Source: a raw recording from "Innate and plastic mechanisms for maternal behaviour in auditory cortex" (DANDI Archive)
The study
Mouse pups away from the nest emit ultrasonic distress calls, and virgin females can learn to retrieve them while co-housed with a mother and litter. The authors imaged calcium in excitatory or inhibitory neurons of female auditory cortex during tones, recorded pup calls and altered calls, to ask how much call sensitivity is innate and how experience and oxytocin shape it.

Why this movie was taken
It is one of many recordings, made at baseline in a pup-naive C57BL/6 virgin before co-housing; the mouse was later imaged again around first retrieval. One grey panel shows in vivo two-photon imaging of a calcium indicator (type not recorded) in excitatory neurons; a cell brightens as calcium rises with firing. Pitch-shifted versions of a pup call were played (the session label suggests call j1a, listed as non-prototypical, with shifts of 3, 6 and 12, probably semitones), but sound times are not stored. The clip runs 0 to 59.14 s, 232 frames at about 3.9 per second, cut from raw frames 694-927 of 980. It has a 3-frame (0.8 s) running mean, slight smoothing, fixed contrast and 1.5-fold enlargement, with no motion or bleaching correction. Brief events are blurred. Scale is not recorded; the picture may be rotated or mirrored.

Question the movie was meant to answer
Do excitatory neurons in a naive female's auditory cortex respond to a pup call when its pitch is changed, and how?

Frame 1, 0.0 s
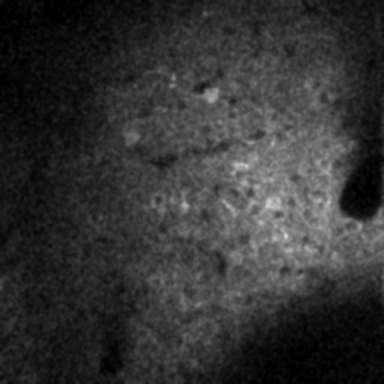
The tissue is the auditory cortex of a mouse that has never met pups, where excitatory neurons receive sound-driven input from the thalamus and from one another, and local inhibitory cells normally keep their firing sparse and brief. A spike opens voltage-gated calcium channels, and the indicator reports the calcium that enters, rising quickly and fading over roughly a second or so as the cell clears it. The experiment asks whether this untrained circuit answers a pup call when its pitch is moved, and whether the same cells tolerate the shift.

At this moment the network looks mostly quiet. Much of the light comes from neuropil, the felt of dendrites and axons, with faint rings where cytoplasmic indicator surrounds a darker nucleus, and a few short bright stretches that are probably dendrites. A handful of somata stand out, including two beside dark, vessel-like gaps and one filled cell within the brightest neuropil. One frame cannot say whether they are firing or simply hold more indicator; filled nuclei would favour the latter. Blood vessels carry no indicator, so they probably make the dark channels and the large void at the edge, while the broad dark margins may be shadowed or poorly labelled. These steady levels are the baseline for judging any response.

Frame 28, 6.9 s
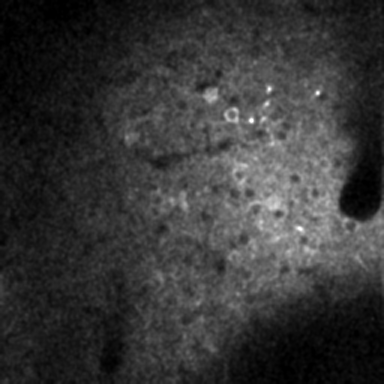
One excitatory neuron has begun firing while most of its neighbours stay quiet. Its soma, just below the steady bright cell by the upper vessel, was a barely visible ring around a dark nucleus. Its calcium jumped at 3.8 s, peaked near 4.3 s, fell by 5.0 s and rose again to a second peak at 6.7 s. Two peaks, rather than one slow decay, suggest at least two bursts of spikes. A small spot beside it brightened slightly later, by 4.6 s, and a compact process farther toward the large void flared strongly from about 4.3 to 5.4 s. The spot strengthened again near 6.9 s with a string of beads nearby. These are probably dendrites or axons crossing the focal plane; their different timing means that some may belong to other cells.

Around 1 s, separate processes in the lower cortex and upper left had flared together and largely faded by 2.3 s, perhaps from a shared input. The neuropil shows no lasting, field-wide rise, so activity is sparse, and without sound times it could be evoked or spontaneous. The filled somata barely changed, which supports heavy indicator loading over firing.

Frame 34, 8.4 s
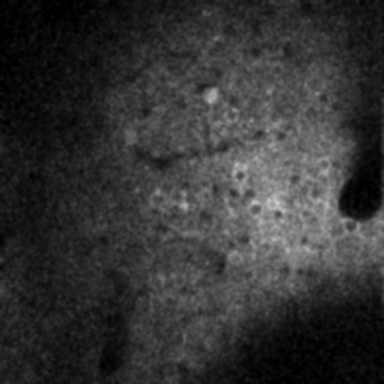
The excitatory neuron below the upper vessel has probably stopped firing, or nearly so, and is clearing its calcium. Its ring fades steadily from 6.9 s and is only faint by 8.4 s, consistent with pumps and exchangers removing calcium while the indicator releases it. The neighbouring spot and bead string fade over much the same period, so they may belong to this cell or have shared its drive. A separate process in the lower cortex had almost gone by 7.4 s.

The neuropil is briefly brighter in every part of the tissue. It stands a few percent above its level at 5 s between 7.0 and 7.6 s, and then falls back by 8.4 s. Weak activity spread over many dendrites and axons could produce this, and a call is one possible cause, but so are spontaneous input and a small change of plane.

In the brightest neuropil, the soma I called filled shows a clear ring and dark nucleus at 7.7 to 7.9 s, then softens; it is probably not nucleus-filled, which weakens my case for heavy loading there. This could be a small calcium rise, but vessel outlines and neighbouring rings also change, so a slight focus shift is as likely, and may add to the fading above. No group of somata brightens with the neuropil.

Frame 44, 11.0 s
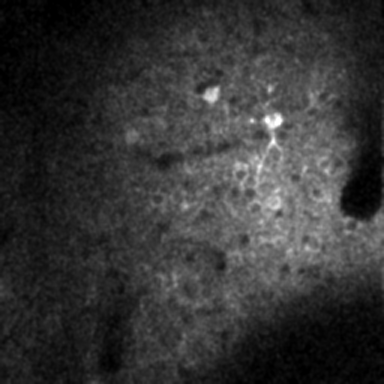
Two neurons begin a calcium rise almost together. The vessel-side soma starts to brighten at about 10.2 s, and a second soma, barely detectable before, stands out to its right from 10.5 s. A stalk appears faintly by 10.5 s, and at 11.0 s the second soma is bright, with a process that forks below it, probably a dendrite. Soma and dendrites gain most of their signal within half a second while the tissue hardly shifts, so a burst of spikes explains this better than movement in depth, although some refocusing may add to it. The near-coincidence hints at shared drive.

Several small processes right of the upper vessel brighten first, between 9.2 and 9.7 s, when calcium also rises briefly in a process in the lower cortex. A shared input, perhaps a call, could explain this, but so could spontaneous activity.

The spot I tentatively linked to the earlier ring neuron flares again while that ring stays dim. It peaks at about 10.2 s and is already fading as the forked cell reaches full brightness, so its owner is unclear.

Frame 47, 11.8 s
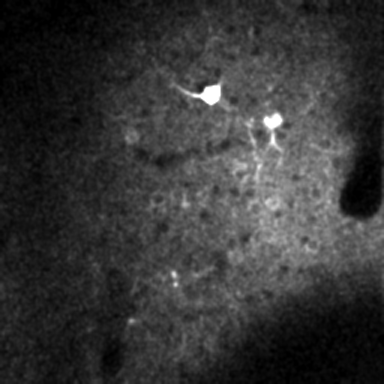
The excitatory neuron beside the upper vessel has probably fired a strong burst. Its soma, already climbing at 11.0 s with much the same outline, brightens sharply by 11.3 s and saturates the display, while a thick dendrite emerges on its left and finer processes show by 11.8 s. Calcium entry through voltage-gated channels as spikes invade the dendrites could explain this. My earlier inference that indicator loading explained this cell's steady brightness missed its capacity to respond.

The forked cell also brightens and stays high, so the two neurons overlap in activity, perhaps through shared drive. Its left branch fades while a separate process appears beside it, and nearby rings change, so tissue movement probably still contributes. That process runs from the spot beside the forked cell, and faintly lines up with the vessel-side neuron, so the spot's owner remains uncertain.

Two spots in the lower cortex also flare, but most somata stay dim: activity remains sparse, and no link to a call can be made.

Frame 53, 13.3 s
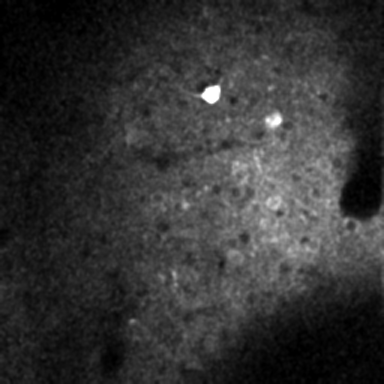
The two active neurons are probably past the peak of their firing and clearing calcium, with dendrites dimming before somata. In the forked cell the side branches fade by about 12.5 s, the stalk is nearly gone by 13.1 s, and the soma drops out of saturation only at about 13.1 to 13.3 s. Thin dendrites have more membrane per volume, so pumps and exchangers can empty them faster than a soma. The vessel-side neuron's left dendrite also fades, but its soma still saturates the display, so a decline, or continued firing, would be hidden there.

Tissue movement remains a strong alternative: the upper vessel's outline softens and a ring appears beside the large void, so the dendrites may partly be leaving the focal plane. The lower-cortex spots, however, dim mostly by 12.5 s, before the clearest of these shifts, which favours real calcium decay there. No new somata join in, so the episode is ending without recruiting the wider network.

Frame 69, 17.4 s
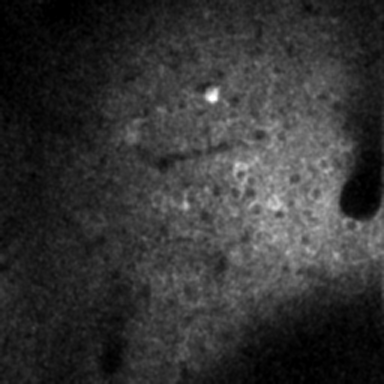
The two strongly active neurons leave their high-calcium state at different times. The forked cell dims through 14.6 s, is a faint patch by 15.4 s and is hard to find by 16.1 s, consistent with pumps and exchangers restoring resting calcium once firing stops. The vessel-side neuron still saturates the display at 16.6 s, then shrinks to a bright core by 17.4 s. Over five seconds above saturation suggests repeated firing or a very large calcium load, so my claim that it was past its peak was premature.

Movement in depth probably contributes: by 17.4 s the vessel below these cells is sharper and many rings clearer, so part of both losses may be the cells leaving focus.

Meanwhile, separate processes flare briefly: one in the lower cortex at 14.6 s, then a spot near the forked cell and a long fibre below the large void around 16.1 s. Their staggered timing suggests scattered inputs or dendritic events, or fibres passing through focus, rather than one shared response.

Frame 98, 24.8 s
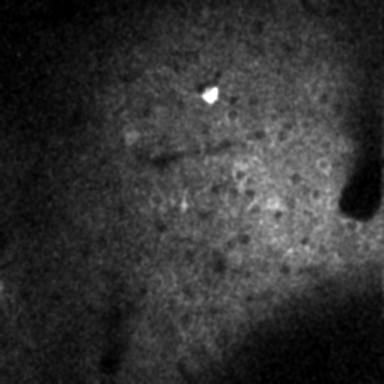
The neuron beside the upper vessel has probably fired a second strong burst. Its soma keeps dimming to a grey, evenly filled outline at 20.0 to 21.0 s, then saturates again by 22.3 s as its left dendrite reappears, and stays bright to 24.8 s. Because the soma stayed in view while it dimmed, calcium clearance explains that decline better than the loss of focus I suggested. It shows no dark nucleus even below saturation, so indicator has probably entered the nucleus; in other preparations such overloaded cells can have slow, abnormal calcium signals, making this cell a poor guide to call tuning.

Just before, at 21.0 s, long thin fibres light up along and above the lower vessel and are gone by 22.3 s, when another appears beside the large void. They are probably axons or dendrites carrying brief activity. A spot at the tissue's left edge flares and fades over similar times.

The forked cell stays undetected and most somata remain quiet, so these events recruit few neurons; shared sound drive remains unproven.

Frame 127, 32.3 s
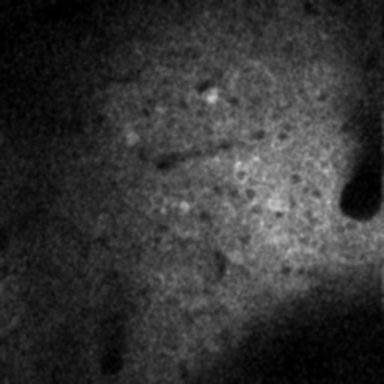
The vessel-side neuron is leaving its second high-calcium episode, and its slow decline fits pumps and exchangers clearing a large load after firing slows. Its soma saturates through 26.1 s, dims by 28.7 s, recovers part of its brightness by 31.0 s, then is greyer again at 32.3 s.

The rebound could be renewed firing, but tissue movement explains it at least as well. The soma in the brightest neuropil shows a clear ring and dark nucleus at 29.7 to 31.0 s and blurs at 28.7 and 32.3 s, just when the vessel-side cell is dimmer and the lower vessel more continuous. I was therefore too confident in excluding focus from this cell's earlier swings, although the size of its 22.3 s rise still suggests a real burst.

A soma-sized patch in the lower cortex brightens around 28.4 to 29.2 s and then fades, perhaps brief activity in one cell. At about 30.2 to 30.7 s a short branched process at the lower neuropil edge and a spot below the large void light up together and are gone by 31.5 s, probably dendrites or axons sharing a brief input. No group of somata brightens together, so the interval offers no clear population response to a call.

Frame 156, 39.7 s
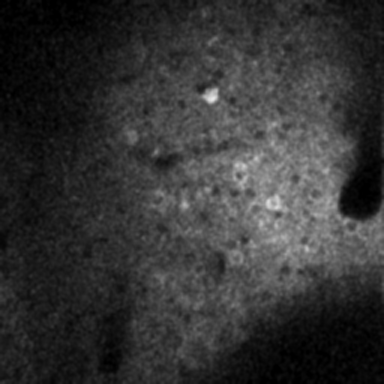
The vessel-side neuron has probably fired a third strong burst. Its soma is grey at 33.0 s, climbs steeply from 33.5 s and saturates the display around 34.0 to 34.5 s, while its left dendrite reappears faintly at 33.8 to 34.3 s, as in both earlier bursts. The soma reaches a far higher level than it had in similar focus at 30 to 31 s, so calcium entry explains this rise better than refocusing. It falls to a light grey by 35.6 s, a shorter episode than the first two.

Its later swings are smaller: it is brighter near 37 and 39.7 s and dimmer at 38.4 s, when the ring in the brightest neuropil blurs, which points mainly to movement in depth.

Small processes at the lower edge of the neuropil flare at 33.3 to 34.5 s, alongside the burst, so shared input is possible. Another neuron shows between 35.8 and 37.1 s as a soma-sized patch directly below the lower vessel, with a short process toward that vessel; it probably fired briefly. A ring neuron near the far end of the lower vessel also stands out from 35.8 s, which could be a modest calcium rise or better focus. Few cells take part, and no group of somata shows a clear response.

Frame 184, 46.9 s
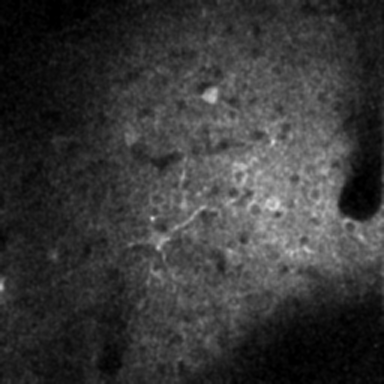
An excitatory neuron's dendritic tree has probably just filled with calcium, though its soma is not clearly in view. From about 46.3 to 46.9 s a branch point in the lower cortex lights up with a long, smooth dendrite running toward the brightest neuropil and finer branches to the left and below. This could be part of an apical tuft from a deeper pyramidal cell, invaded by a spike burst or a local dendritic calcium spike. Focus is a weak explanation, because the tissue holds a nearly constant depth while the arbor appears.

A beaded process below that vessel, a spot near its far end and the left-edge spot brighten over much the same interval. Shared input, possibly a call, could drive them, but so could spontaneous activity.

Earlier, several separate processes flared together at 40.2 to 40.5 s: a short one in the lower cortex, a spot near the forked cell's former position and a few others. The vessel-side soma brightened modestly at that moment, then settled to grey by 46.9 s. Two spots near the forked cell's former position flashed at 42.0 s, then one at the lower neuropil edge at 43.3 s, each brief. No group of somata joins in.

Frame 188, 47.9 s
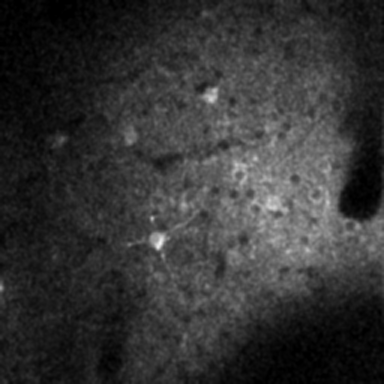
The arbor that filled with calcium belongs to a neuron whose soma lies at the apparent branch point. A cell body emerges there at 47.1 s and is rounded and bright by 47.4 to 47.6 s, with dendrites radiating from it. That corrects my apical-tuft reading: these are more likely proximal, perhaps basal, dendrites of a local pyramidal cell.

The tissue keeps nearly the same depth from 46.1 to 47.6 s, so the soma's rise is a real calcium signal. It peaks about a quarter of a second after the dendrites. That need not mean activity spread inward, since spikes invade dendrites within milliseconds; indicator signals rise and decay more slowly in the soma than in dendrites in other cortical pyramidal cells [PMC6974354]. The long dendrite thins and the finer branches fade by 47.9 s while the soma stays bright, which fits faster clearance in thin processes; the plane starts to shift only about then.

A dim soma far to the left more than doubles in brightness over the same period, peaking near 47.4 s, so it probably fired too; the nearer left soma changes little. The beaded process, the spot by the vessel's far end and the left-edge spot also fade. The coincidence suggests shared input to a few cells, but not a population response.

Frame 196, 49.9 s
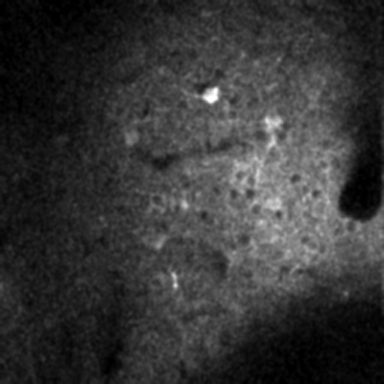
The vessel-side neuron has probably begun a fourth strong burst. Its soma, slightly dim at 49.2 s, saturates by 49.9 s within the same outline, and its left dendrite reappears, as in the earlier bursts. The plane is still on the side where this cell usually looks dimmer, so calcium entry explains the rise better than focus.

Across the lower vessel's far end, another neuron lights up: a spot on its stalk appears by 49.2 s, an irregular soma-like patch by 49.7 s, then a long dendrite running into the brightest neuropil. This may be the forked cell returning. If so, the pair again overlap in activity, hinting at shared drive, though movement in depth could have helped reveal this cell. A short process in the lower cortex also flares by 49.7 s. Just before, at 48.9 to 49.4 s, the neuron directly below the lower vessel brightens modestly with a thin process running toward the brightest neuropil, where it had shown near 36 s.

The lower-cortex neuron meanwhile loses its dendrites by 48.6 s and its soma fades to a faint wedge. Clearance fits the early dimming, but a dark channel emerging beside it indicates that focus loss contributes. Most somata stay quiet, and no call link can be made.

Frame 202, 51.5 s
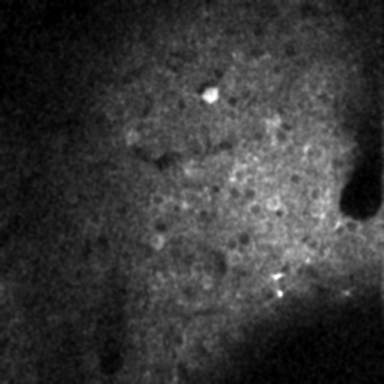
The two overlapping neurons are probably past this burst. The vessel-side soma stays saturated to about 50.9 s and is only slightly less bright at 51.5 s, while its left dendrite, strongest around 50.2 to 50.4 s, fades and is gone. In the possible forked cell, the long dendrite thins by 50.4 s and is lost by 50.7 s, while the stalk and soma dim more gradually. Thin processes losing signal first again fits their faster calcium clearance.

The long dendrite's loss is rapid for indicator decay, however, so tissue movement probably helped. From 50.9 s the ring in the brightest neuropil regains its dark nucleus, and by 51.5 s the lower-cortex neuron's faint wedge is a rounded soma, more likely refocused than newly active.

The short lower-cortex process fades by 50.9 s. Two neighbouring spots at the lower neuropil edge flare from 51.2 s, perhaps parts of one dendrite or axon. Most somata show no clear rise, so no broad call response is evident.

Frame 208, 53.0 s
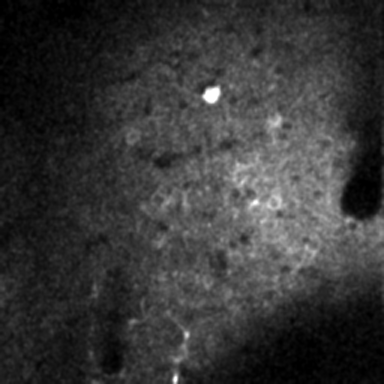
The vessel-side neuron probably keeps firing, or fires again: its soma, slightly dim at 51.5 s, is saturated across the same outline by 52.5 to 53.0 s. The left dendrite shows at most faintly and the ring in the brightest neuropil sharpens over the same period, so refocusing may account for much of the gain. My remark that this burst was probably past is therefore uncertain.

At the tissue's lower edge, a neurite brightens from 51.7 s, a branch beside the dark channel joins by 52.0 to 52.2 s, and a beaded, forked process links up by 53.0 s. These may be dendrites of an active neuron outside the field. A spike would invade them within milliseconds, so the staggered appearance suggests movement in depth or separate calcium events.

The two spots at the neuropil edge fade by 52.5 s. In the brightest neuropil, spots appear in sequence toward the ring, perhaps an oblique fibre crossing the focal plane. Few somata take part, so no population call response is evident.

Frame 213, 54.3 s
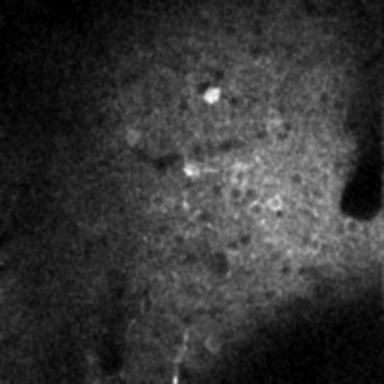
The excitatory neuron directly below the lower vessel has probably just started a strong burst. Its soma showed in the same place near 36 and 49 s and was a faint patch again from about 53.3 s; it brightens abruptly between 54.0 and 54.3 s, as a thin process running toward the brightest neuropil stands out with it. Spikes opening calcium channels in both soma and dendrite would produce this joint rise. The cell was much dimmer at a comparable depth near 53.0 s, which favours real firing over refocusing.

The tissue is also moving in depth, which may alter how clearly other cells show: the ring neuron left of that vessel loses its dark nucleus, a dim soma emerges beside the lower-edge neurite, and the possible forked cell fades to a pale outline. The spot beside the brightest-neuropil ring dims by 53.5 s, and a second ring then appears there, so it may have been part of that cell's rim rather than the oblique fibre I suggested.

The lower-edge neurite loses its upper branches by 54.0 s, and the vessel-side soma dims slightly, through clearance, defocus or both. One active cell among many quiet ones is not a population call response.

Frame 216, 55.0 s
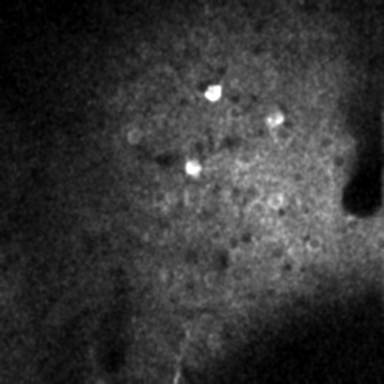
The neuron directly below the lower vessel is probably in a strong burst: its soma rises from patchy brightness at 54.3 s to saturation by 54.8 s and stays there, which supports my reading that spiking had just begun. Its process toward the brightest neuropil is nearly lost by 55.0 s, through faster clearance, loss of focus or both.

A second soma, right of the upper vessel and probably the possible forked cell, brightens from a pale outline at 54.5 s to a strong, uneven patch by 55.0 s, with a stalk below it. The vessel-side neuron also returns to full saturation. The running mean stretches sudden rises, so the three may be nearly synchronous, hinting at shared input, perhaps a call.

Movement in depth remains a rival: the ring neuron left of the lower vessel regains its dark nucleus as the lower-edge neurite dims. It is less convincing for the soma below the vessel, whose gain is large. Most somata remain quiet.

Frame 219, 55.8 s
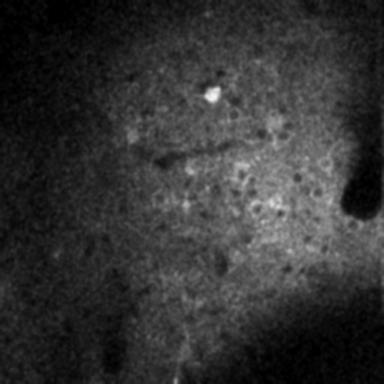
Tissue movement in depth is probably carrying two of the three bright neurons out of the focal plane, so their calcium may still be high. The soma directly below the lower vessel falls from saturation at 55.0 s to a small faint patch by 55.8 s, and the possible forked cell fades to a pale outline with a thin stalk. This is fast for pumps and exchangers emptying a heavily loaded soma. Over the same frames the lower vessel becomes a continuous channel, the brightest-neuropil ring blurs while its neighbour sharpens, and new rings appear near the large void.

This sudden loss does not undo the evidence for firing in the soma below the vessel: it was dim in much the same plane near 53.0 s and more than twice as bright by 54.5 s. For the forked cell, which was already visible in that plane, refocusing could have produced much of the rise, so the pair's apparent synchrony is less secure.

The vessel-side soma dims only moderately, and a faint left dendrite shows at 55.8 s, so its calcium stays high. The newly visible rings are dim, giving no sign of a population call response.

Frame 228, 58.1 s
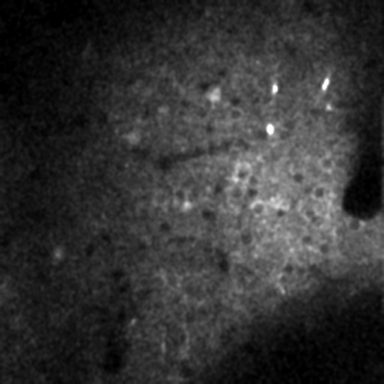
A neuron, or a few neurons sharing input, has probably just sent a strong calcium signal through its dendrites right of the upper vessel. One spot shows faintly at 56.8 s; by 57.3 s three compact bright spots and a weaker fourth stand out together, and all persist to 58.1 s. Their small, elongated outlines suggest dendrites cut across by the focal plane. Separated branches of one tree rising almost together fit spikes invading it, though a call or other shared drive to several cells is possible.

One spot lies where the possible forked cell's soma faded by 56.8 s, so the plane may now cut that cell's dendrites. Movement could therefore have revealed them, but most rings change far less, which favours a real rise.

The vessel-side soma dims to grey by 58.1 s while the brightest-neuropil ring regains its outline, so calcium clearance explains this decline better than defocus. No group of somata joins in, leaving a population call response unproven.

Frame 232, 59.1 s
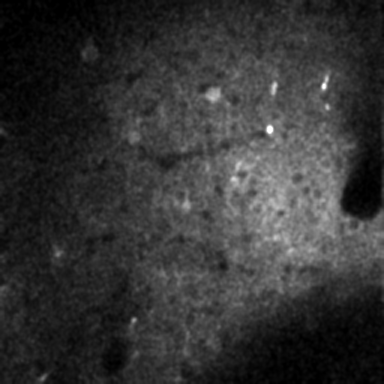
The dendrites right of the upper vessel are probably clearing calcium, but movement in depth is mixed in. Three stay bright to 58.9 s; the weak fourth strengthens by 58.6 s and is small again at 59.1 s. By then the branch nearest the vessel has dropped to grey, while the one below it still saturates the display. One tree invaded by spikes should load almost at once, so this staggering weakens my single-tree reading and suggests several cells or a shifting plane. The outermost spot's bright point slides along its process, as expected of an oblique dendrite being recut.

The brightest-neuropil ring and its neighbours lose their outlines by 59.1 s, and a dim soma emerges toward the upper left, supporting movement. The vessel-side soma stays grey, with no new burst.

The recording ends with sparse, scattered activity in this naive cortex. Without sound times, it cannot show whether a pitch-shifted call drove any of these neurons.

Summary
Excitatory neurons of auditory cortex integrate thalamic and local input. When they spike, calcium enters through voltage-gated channels and is then removed by pumps and exchangers, while local inhibition normally keeps firing sparse. Here, calcium rose strongly in only a few cells and processes. A ring neuron rose twice, at 3.8 to 4.3 s and near 6.7 s, and faded by 8.4 s. The vessel-side neuron probably fired strong bursts from about 11, 22, 33.5 and 49.9 s. It stayed saturated for over five seconds in the first, and after the last it remained high to 55.8 s and was grey by 58.1 s. The forked cell rose with it at 10.5 to 11 s and perhaps again near 50 and 55 s. A lower-cortex neuron filled its dendrites and soma at 46.3 to 47.6 s while the tissue held steady in depth, and a far-left soma brightened with it. The neuron below the lower vessel showed near 36 and 49 s and burst at 54.3 s. A lower-edge neurite lit up by 53.0 s and dendrites right of the upper vessel at 57.3 s. Tissue movement in depth contributed to many other appearances and losses, especially after 48 s. Neuropil varied by several percent, and most somata stayed dim.

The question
This movie alone does not answer it. Some excitatory neurons in this naive cortex were probably active: the vessel-side soma goes from grey at 0.0 s to saturated at 13.3 s, grey at 46.9 s, saturated at 53.0 s and grey at 59.1 s. At most a few somata rose together, which weighs against a large, widespread response. Sound times are not stored, but another naive female recorded with pitch-shifted calls shows neuropil rising, and single somata flashing, about every 10.2 s in six of six cycles; a third mouse shows a similar rhythm. Those signals are probably locked to the calls. Neuropil here has no such 10.2 s rhythm, although a repeated rise of about 4% would have been detected, and the vessel-side bursts fall at varying delays on that schedule. If the calls came at the same pace, this field gave no reliable shared response to them. A cell responding to one shift only, or failing on many trials, could still be missed, so insensitivity is not shown. Answering would need the stimulus times, repeated trials per shift and motion correction.

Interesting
1. The vessel-side neuron holds high calcium for seconds and shows no dark nucleus (13.3, 53.0 s). It could be repeatedly bursting, or overloaded with indicator and handling calcium abnormally, as nucleus-filled cells do in other cortex [PMC9699699]. Its large rises are fairly certain; the cause is not. Targeted electrical recording, nuclear-marker imaging and lower indicator expression would separate these.

2. The vessel-side and forked cells begin to brighten within about half a second of each other near 10.5 s, and are perhaps bright together near 50 and 55 s. They might share input or be connected. The first overlap came with little movement, but confidence in the later ones is low, because movement changes the forked cell's visibility. Fast volumetric imaging with and without sound, then paired recordings, would test this.

3. Dendrites sometimes stand out without a visible active soma (53.0, 59.1 s). Local dendritic calcium spikes are possible, but spikes from somata outside the plane are at least as likely: the soma of the 46.9 s arbor appeared within half a second, and in layer 5 cells of visual cortex only 1.4% of apical tuft events lacked a somatic event [PMC6974354]. Imaging soma and dendrites simultaneously in sparsely labelled cells, with depth tracking, would decide.

